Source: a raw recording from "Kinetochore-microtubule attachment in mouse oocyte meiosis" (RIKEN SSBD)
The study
The authors ask how the stability of attachments between kinetochores and spindle microtubules is controlled in space and time during meiosis I in mouse oocytes, looking at kinases and phosphatases that may act there.

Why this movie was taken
It is one of a set of recordings of oocytes expressing different regulatory subunits of the phosphatase PP2A (B56, B55 or PR72), each fused to three mEGFPs; nobody chose it for what it shows, and it may be uneventful. Here the subunit is B56, according to the folder name. Left panel: B56 fusion in green and H2B-mCherry (chromosomes) in magenta, a maximum projection of 17 confocal planes 1.5 µm apart, so depth is lost. Right panel: transmitted light, middle plane only. 66 frames, about 15 min apart, 0 to 975.9 min; field 30 µm, 0.068 µm per pixel. No drug or stimulus is stated. The stage at the first frame is not recorded. Jumps of the whole field are probably the microscope re-centring. Images are smoothed, gamma 0.8, with one fixed contrast per channel, so weak green may be mostly background; bleaching is uncorrected.

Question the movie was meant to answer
Where in the oocyte is the B56 fusion found relative to the chromosomes, and does its signal change over time?

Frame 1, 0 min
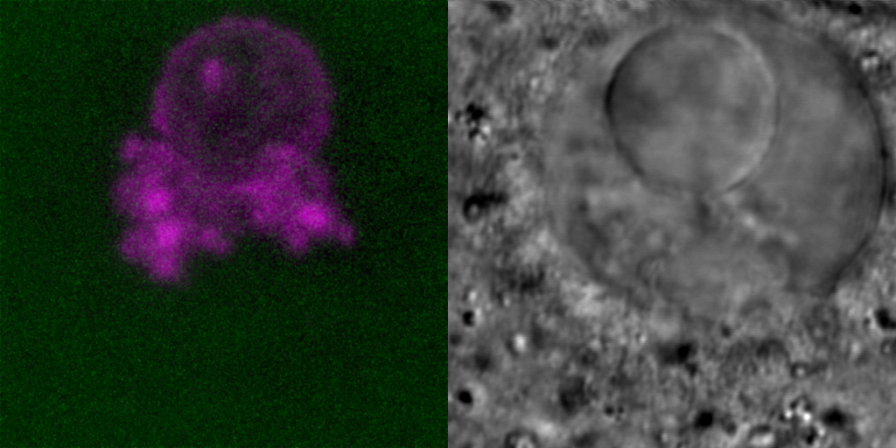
This is a mouse oocyte at or near the end of prophase I arrest, with its chromosomes still inside the germinal vesicle, the large oocyte nucleus. The smooth, round nucleus, about 23 µm wide, stands out from granular cytoplasm and holds a nucleolus of roughly 11 µm. H2B-mCherry rims the nucleolus and fills clumps on one side of it, the "surrounded nucleolus" arrangement typical of fully grown, meiotically competent oocytes. The brightest spots are probably clustered pericentromeric heterochromatin. The nuclear edge is crisp on one side but hard to follow beside the chromatin clumps, so envelope breakdown may be near, though one optical plane cannot settle this.

On resuming meiosis, an oocyte normally activates CDK1, dissolves the envelope, condenses its bivalents and builds a spindle without centrosomes. Kinases such as Aurora B/C destabilise wrong kinetochore attachments, and PP2A carrying a B56 subunit is thought to oppose them; in mitosis BubR1 brings it to outer kinetochores and shugoshin to centromeres [PMC7072534]. The movie asks when, and whether, B56 gathers there.

For now the B56 fusion is mostly kept out of the nucleus. Its diffuse signal is about a third lower over the nucleolus, nucleoplasm and chromatin than over the surrounding cytoplasm, so at least part of it is real cytoplasmic B56 rather than background. The intact envelope therefore probably separates this phosphatase from the chromosomes.

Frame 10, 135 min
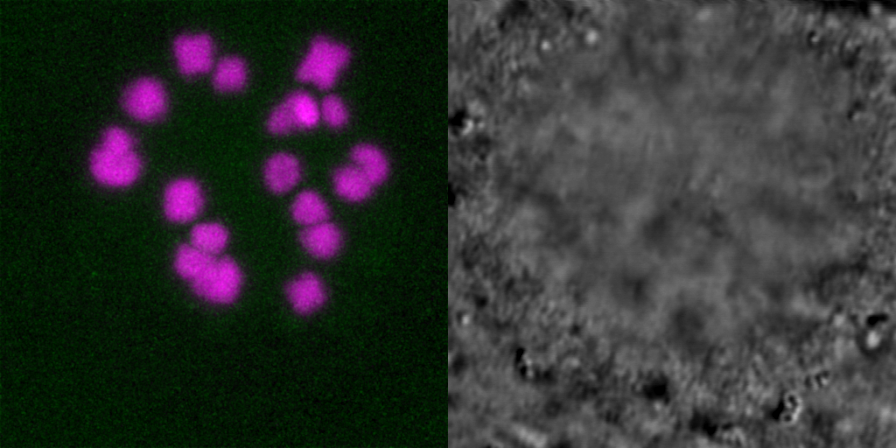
The oocyte has resumed meiosis and entered prometaphase I. By 15 min the nuclear outline and nucleolus are already gone and the chromatin has compacted into intense H2B-mCherry masses, so envelope breakdown came within a quarter of an hour, supporting the earlier hint that it was near. CDK1 and condensins probably drive this. The B56 fusion enters at the same step: the former nuclear region turns from darker than the cytoplasm to as bright or slightly brighter, as expected once the envelope no longer keeps it out.

The chromosomes then move outward more slowly. A cluster about 13-14 µm across opens into an arc by 45 to 60 min and into a hollow ring about 18-20 µm wide, made of separate compact bodies, by 75 to 105 min; by 135 min some bodies lie inside it. Some are cross-shaped, as expected of bivalents joined by chiasmata. In other mouse oocyte studies, a growing microtubule ball pushes bivalents to its surface, where they form a prometaphase belt. The empty centre and granule-poor zone fit that, but microtubules are unlabelled and depth is lost.

B56 still shows no spots or halo on the bivalents. Its overall brightness rises and falls with the transmitted light, so those swings are imaging rather than biology.

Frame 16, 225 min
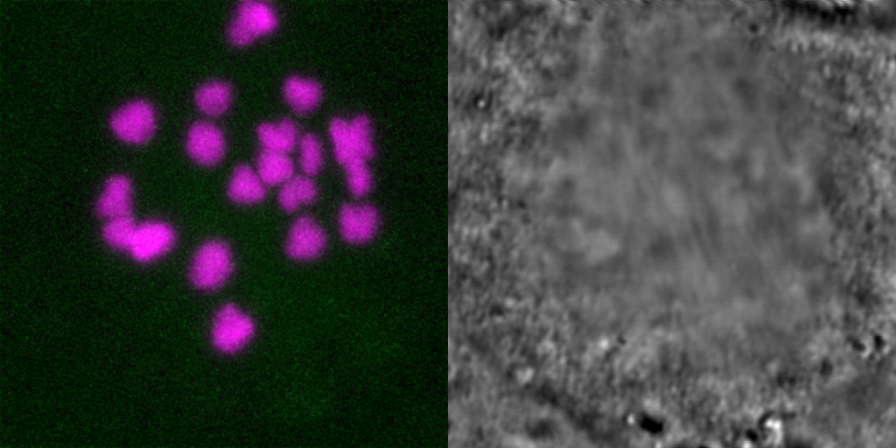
The oocyte is still in prometaphase I: its bivalents stay scattered, but they change partners and places more strongly in the second half of the interval. Until about 180 min most shift only a little per frame. From 195 min neighbours regroup so much that individuals cannot be followed reliably, and by 225 min several crowd to one side while two lie at opposite extremes about 20 µm apart. No metaphase plate has formed.

Faint parallel streaks now cross the granule-poor zone, probably bundled microtubules of a spindle becoming bipolar. Growing poles and motors would reshuffle the bivalents while kinetochores make and lose immature attachments; in other mouse oocyte work, several rounds of correction precede bi-orientation. A rotating spindle could also contribute, since projection hides depth. Curved or rod-like chromatin seen briefly may be bent bivalents or overlaps.

B56 still shows no enrichment on bivalents. A very faint haze beyond them, from about 195 min, may be autofluorescence.

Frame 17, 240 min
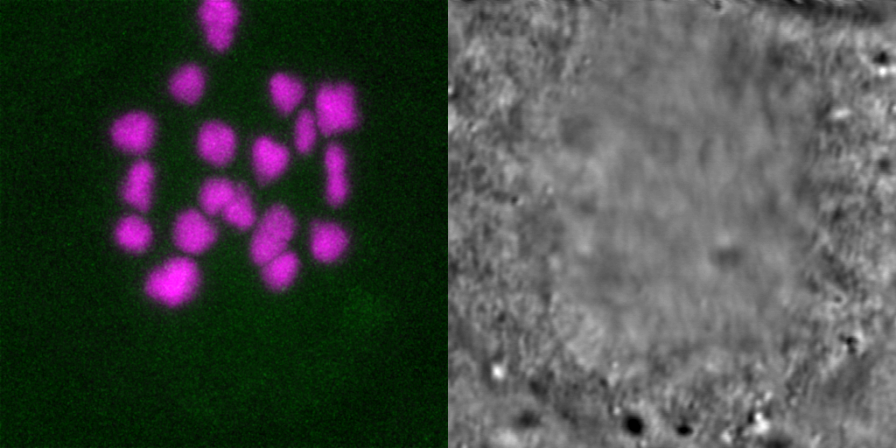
The oocyte remains in prometaphase I and its spindle is probably still sorting bivalents, which are now spread more evenly, with no metaphase plate. The crowd on one side has loosened, and the isolated bivalent at one extreme is gone from that position, with the nearest candidate about 5 µm closer to the others. The opposite outlier stays apart and is cut by the field edge. Matching bivalents across 15 minutes is uncertain.

Several bivalents are now elongated in roughly the same direction, including a slender one about 4 µm long, and the faint streaks in the granule-poor zone run broadly parallel to them. This would fit kinetochores pulling homologues toward opposite poles while chiasmata resist. Side-on orientation or overlap in projection could also make rods, and without kinetochore or microtubule labels tension remains a guess.

B56 still forms no spots on bivalents, even on the elongated ones. A vague haze outside the chromosome group is too faint to call recruitment.

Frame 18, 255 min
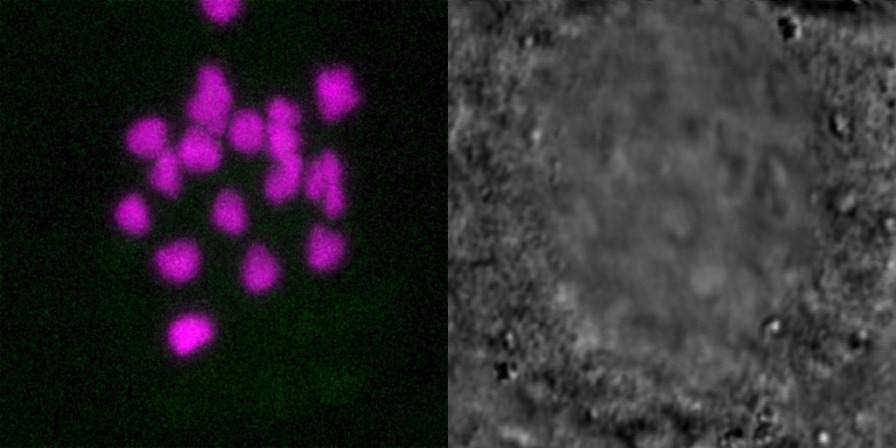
The oocyte is still in prometaphase I, and its bivalents keep trading places rather than gathering at an equator. Many have crowded into the half of the group toward the field-edge outlier. At the opposite end, the brightest bivalent, if brightness identifies it correctly, has moved about 3.5 µm outward and now stands alone. The chromosomes therefore span at least 22 µm along the direction of the earlier streaks, against roughly 16 µm across it.

If that direction is the spindle axis, the two outliers may lie near opposite poles, as expected of bivalents pulled mainly from one side. Correcting them would require releasing and remaking kinetochore attachments, the process PP2A-B56 is thought to help balance. Spindle tilt could also contribute, and poles are unlabelled.

B56 forms no spots on any bivalent, including the outliers. Its overall signal drops abruptly, but transmitted light darkens too, so this probably reflects imaging rather than B56 loss. A faint haze beyond the chromosomes remains uninterpretable.

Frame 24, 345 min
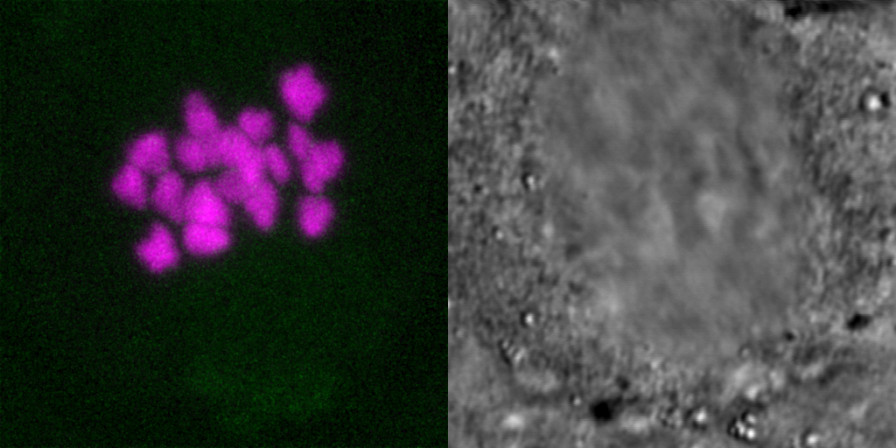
The oocyte is now congressing its bivalents, moving from scattered prometaphase I toward a metaphase I plate. Along the streak direction, the H2B-mCherry bodies draw in from at least 22 µm to about 14 µm, while the width across it stays near 16 µm. This one-axis contraction argues for transport toward a spindle equator rather than general clumping, and supports the streaks marking the spindle axis.

Outliers join in turn. Those nearest the field edge are back with the group by 285 min. On the opposite side, others still lie apart at 300 min and a touching pair at 315 min, but none is isolated there by 330 min. Kinesins and kinetochores gaining attachments from both poles probably drive this, with released and remade attachments rescuing stragglers. The band remains thick and oblique, with little tightening from 330 to 345 min, so full bi-orientation is not shown.

B56 may be starting to gather weakly on the bivalents. A few faint B56 dots lie at their margins, and by 330-345 min its signal over chromatin rises slightly above the surroundings. Both signs are barely above noise. At this stage, two other oocytes expressing the same fusion carry clear dots at bivalent ends, where kinetochores lie, so recruitment here is probably present but near the detection limit. The faint haze lies among granules beyond the streaked zone, making autofluorescence plausible.

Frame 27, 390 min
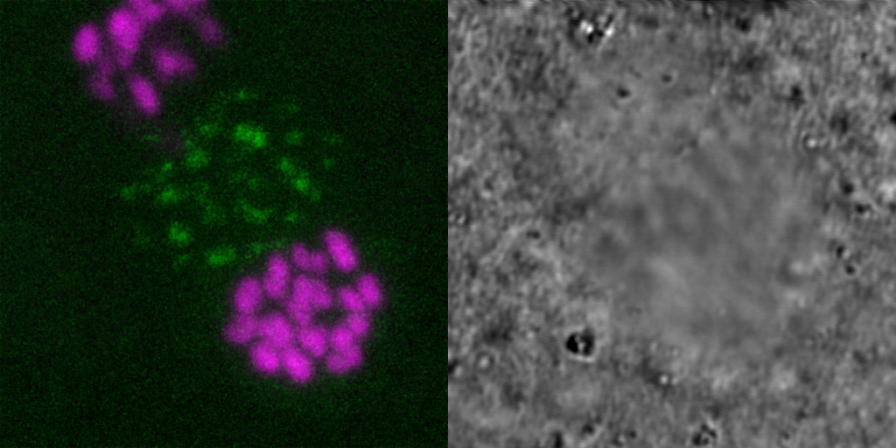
The oocyte has entered anaphase I, and B56 gathers visibly for the first time, between the separating homologues rather than on them. The thick band of bivalents persists at 360 min. By 375 min more than 20 smaller bodies spread across about 15 µm, too many for 20 intact mouse bivalents, so homologues are probably already parting along a tilted axis. By 390 min two sets lie roughly 20 µm apart, one cut by the field edge, the other packed into about 10 µm. Separase has presumably cleaved arm cohesin and released the chiasmata.

B56 forms discrete patches across a zone about 12-14 µm wide between the sets; H2B-mCherry shows no matching rise, arguing against an exposure change. They may be overlapping microtubule bundles of the spindle midzone. In mitotic cells, PP2A-B56 binds KIF4A there and counteracts Aurora B. Material left behind by departing chromosomes is an alternative. B56 is not visibly enriched at centromeres, where shugoshin-PP2A is thought to protect sister cohesion, but weak recruitment could be missed.

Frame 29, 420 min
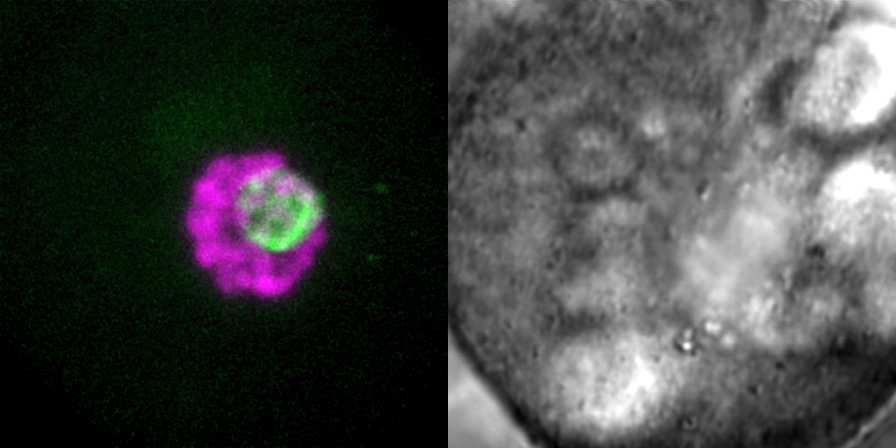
The oocyte has moved into late anaphase or telophase I, and its midzone is probably being squeezed by the cytokinetic ring that will cut off the first polar body. B56 still lies in separate patches between the sets at 405 min, across about 12 µm. By 420 min it forms a much brighter disc about 5.5-6 µm wide, with a dotted interior and a stronger rim on one side, and its summed signal roughly triples. This resembles constricted, tightly bundled midzone microtubules seen end-on, and favours the midzone over material left behind by chromosomes.

The visible homologue set has packed from separate bodies into a mass about 9 µm wide. Because depth is lost, B56 overlapping it probably lies above or below it, with the axis now tilted towards the viewer; chromatin binding is a weaker alternative. The partner set is out of view or stacked along that axis.

A strongly curved cell edge now shows around the visible set, meeting another surface at a cleft at 405 min. It could bound the oocyte or the polar body forming around these chromosomes, so completed cytokinesis is unproven.

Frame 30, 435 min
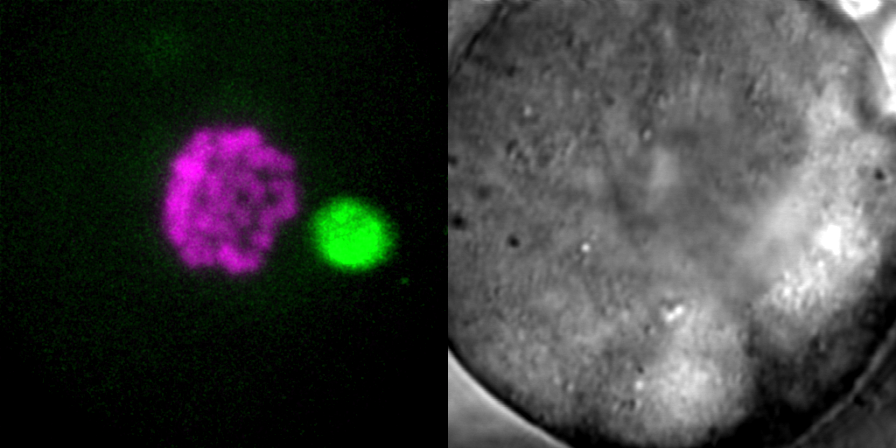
The oocyte is finishing meiosis I, and its midzone is probably maturing into a midbody where the first polar body is being cut off. B56 now fills a nearly solid body about 5-6 µm wide, no narrower than at 420 min but brighter at its centre and without most of the dotted interior. Its summed signal rises by only about a tenth or less, though the brightest part is saturated, so the change is probably mostly packing of B56 on tightly bundled, overlapping microtubules rather than much new recruitment; a change of tilt could contribute.

B56 and the visible homologue set, about 2 µm apart centre to centre at 420 min, now lie about 8 µm apart with a clear gap. Their earlier overlap was therefore stacking in depth, making chromatin binding unlikely. The axis has probably tilted, though true separation could add to this. The homologue set stays about 9 µm wide, still lumpy and without visible B56.

The edge now closes around most of the set as a rounded cell only about 35 µm across in this plane, against 70-75 µm for a mouse oocyte. The visible chromosomes may therefore lie in the first polar body, unless the plane grazes the oocyte. The partner set is still not seen, so completed abscission remains unproven.

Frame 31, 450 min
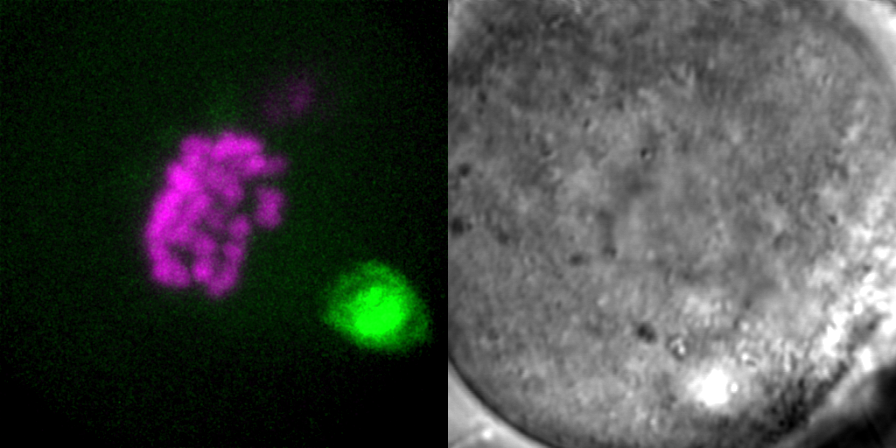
The followed homologue set, perhaps inside the first polar body, is leaving telophase I and loosening without decondensing. The packed mass opens into distinct H2B-mCherry bodies, especially on the side facing B56, and lengthens to about 11 µm. Mouse oocytes normally skip interphase between divisions, so these are probably dyads being taken up by new microtubules, although a changed viewing angle could also separate them in projection.

The midbody and this set move further apart, from about 8 to 12.5 µm centre to centre, through true separation, continued rotation or both. B56 now has a dense core about 4 µm wide and a paler skirt reaching about 7 µm, mostly toward the homologues. The skirt may be microtubules splaying from the midbody, tilted into view, or B56 starting to disperse; its summed signal has not fallen, which favours rearrangement. The dyads show no B56 enrichment.

A dim, blurred H2B-mCherry patch appears about 10 µm from the set. It could be partly imaged partner chromatin, but it does not lie beyond the midbody as expected. Abscission remains unproven.

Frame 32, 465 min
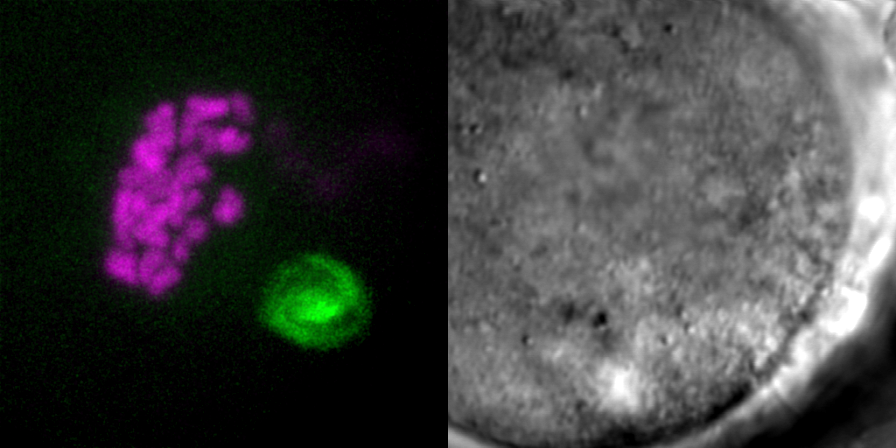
The midbody is being remodelled: B56 leaves its dense core and now marks a hollow, cup- or ring-like body around a weaker centre. The body stays about 7 µm wide, but its core shrinks to a dim streak about 3 µm long, surrounded by a darker zone and a rim strongest on one side, while its summed signal falls by about a fifth. B56 was probably partly released and partly redistributed as central microtubules reorganised, though tilt may expose the shell. In mouse oocytes, the midbody-ring protein MKLP1 forms a bulging cap that protrudes toward the polar body and later regresses [PMC10654508], which could give this shape. The rim makes simple dispersal of the earlier skirt less likely.

The followed dyads keep separating, their group lengthening from about 11 to 14 µm roughly broadside to the midbody, with one body apart on that side. They stay condensed without visible B56, as expected if new microtubules are capturing them. The gap to the midbody hardly changes, so rapid separation has stopped.

In projection, the midbody lies inside the mid-plane outline of the followed cell, so the sister cell may be above or below. Dim H2B-mCherry traces could be its out-of-focus chromatin; abscission remains unproven.

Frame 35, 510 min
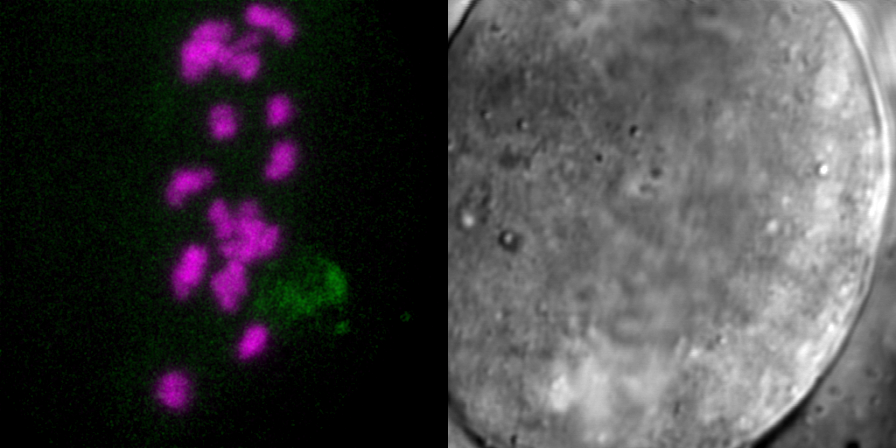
The dyads scatter without decondensing, in a prometaphase II-like state, while B56 evens out across the midbody remnant. The group lengthens from about 14 to over 20 µm by 480 min, then more slowly to about 27 µm, reaching the field edge. Forked and heart-shaped bodies on the way fit sister chromatids still held at their centromeres. Growing microtubules with uneven kinetochore attachments could spread dyads this way before congression, but microtubules are unlabelled. The countable bodies suit one set of about 20 dyads better than both sets.

B56's bright core fades by 480 min and its body is nearly even at 495 min, yet most of its summed signal is still there. Then, in a single step, only a dim patch with a one-sided rim remains at 510 min. The mid-plane view shifts at that same step and the total H2B-mCherry drops too, so the body has probably slid largely out of the imaged stack; disassembly of midbody microtubules may add to the loss but is not shown. The remnant hardly moves sideways; dyads spread up to it, one overlapping it in projection. No B56 gathers on dyads, and abscission remains unproven.

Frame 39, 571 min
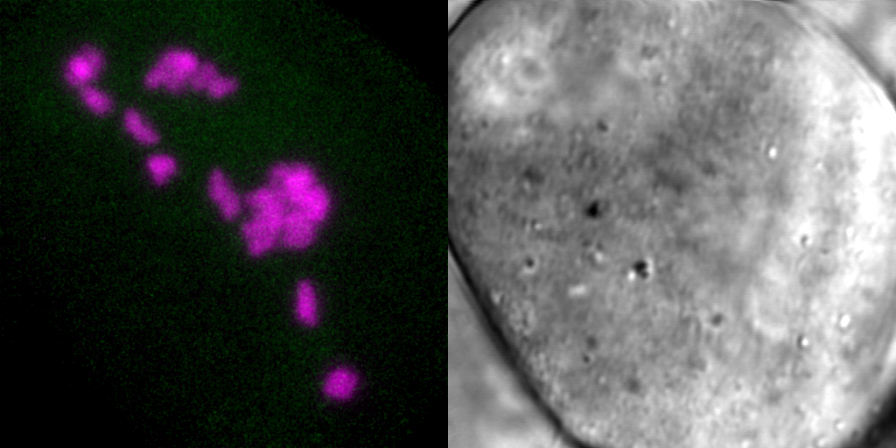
The cell stays in a condensed, prometaphase II-like state, and its dyads fail to congress. They remain strung over about 28 µm; several crowd by 525 min into a lumpy 6 µm mass that persists, while others form a chain or stand apart at the far end. No equatorial plate has formed. A poorly organised spindle with weak kinetochore attachments could explain this, but microtubules are unlabelled. The string and cell outline tilt together, so the whole cell probably rotated.

This cell is probably the first polar body. Its mid-plane outline fits a circle about 35 µm across, against 70-75 µm for a mouse oocyte. Its faint B56-channel haze, summed through about 24 µm of depth, ends at that same outline; had the plane grazed the top of the oocyte, deeper planes would spread the haze well beyond it. That is large for a polar body, but would explain dyads with too few spindle components to form a plate.

The midbody remnant goes out of view: only a small B56 rim patch remains at 525 min, and almost nothing from 540 min, through movement out of the stack, disassembly or both. No B56 appears on dyads, whereas egg dyads of two other oocytes with this fusion carry bright B56 by about this time, again pointing to a polar body.

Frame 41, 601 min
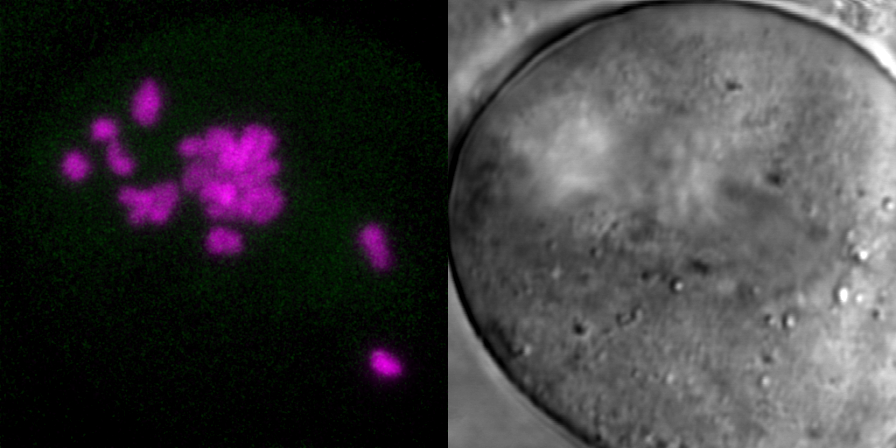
The dyads are gathering at one end of their string without forming a metaphase II plate, so the cell, probably the polar body, remains in a prometaphase II-like state. From the main mass to the farthest dyads of the chain shrinks steadily from about 17 to 11 µm, and the mass takes in neighbours, growing from 6 to about 7 µm despite a brief split at 586 min. The two dyads beyond it are left behind, the outer one now 16 µm from the mass rather than 12.

Chain dyads now partly ring a pale, granule-poor zone that has stayed with them. It may be a microtubule-rich pole drawing dyads in through one-sided attachments, though rotation and projection could contribute.

B56 stays off the dyads, but at 586 min a patch about 5.5 µm wide appears at the field edge, beside the cell margin and without matching H2B-mCherry. Its width and place fit the midbody remnant coming back into view; debris is also possible.

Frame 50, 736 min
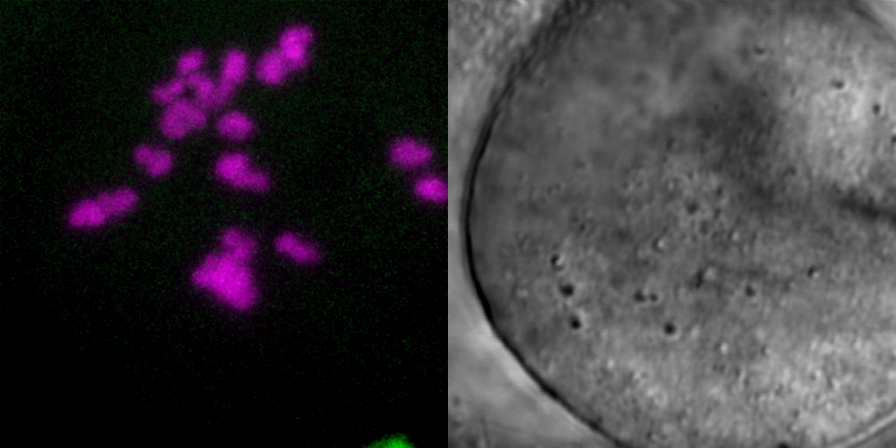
The cell is still in a prometaphase II-like state, and its gathered dyads have dispersed rather than forming a plate. The 7 µm mass stretches into loosely touching H2B-mCherry bodies by 631 min and opens further by 646 min; afterwards, dyads rearrange more slowly. A smaller clump forms at one end by 691 min and persists, now about 4-5 µm across. The two outlying dyads, if correctly matched, draw from about 8 to 3 µm apart but do not rejoin the group.

Attachments that fail to become stable and bipolar could explain such regrouping, though rotation also changes the projection. The dyads no longer ring one pale zone, weakening my pole idea. Almost six hours after anaphase I, a healthy egg would probably have a plate, and two other oocytes with this fusion do. The lack of one fits polar-body chromosomes best, with a defective spindle in an egg less likely.

B56 stays off the dyads, while in those other eggs it is concentrated on them by now. A bright B56 body without H2B-mCherry recurs beside the cell margin from 661 to 736 min, about as bright as the midbody remnant was before it went out of view, so B56 probably persists there for hours; debris remains possible.

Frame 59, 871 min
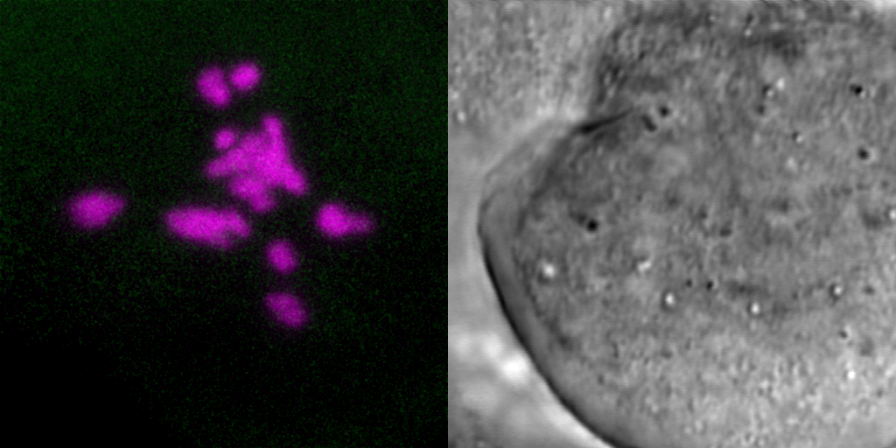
The cell is still in a prometaphase II-like state, but its dyads are gathering again, including stragglers. Loose bodies form a hooked arc by 811 min, close up from 826 min and make a mass about 6.5 µm wide by 871 min. The outlying pair comes in from about 14 to 7 µm from this mass. Another outlier, seen from 751 min, drifts out to about 19 µm by 781 min and then closes to about 10 µm. Two dyads end up apart on the opposite side after 841 min, and no plate forms.

Motors on a weak or disorganised spindle could draw dyads in without stable bipolar attachment; rotation or clumping remain alternatives.

The smooth cell outline becomes notched and lobed from 781 min, smooths at 841 min and is deeply indented again from 856 min. This may be cortical contraction, as in a polar body starting to bleb or fragment, a neighbouring cell pressing in, or another optical plane through the cell.

B56 remains off the dyads, and its marginal body is out of view by 751 min.

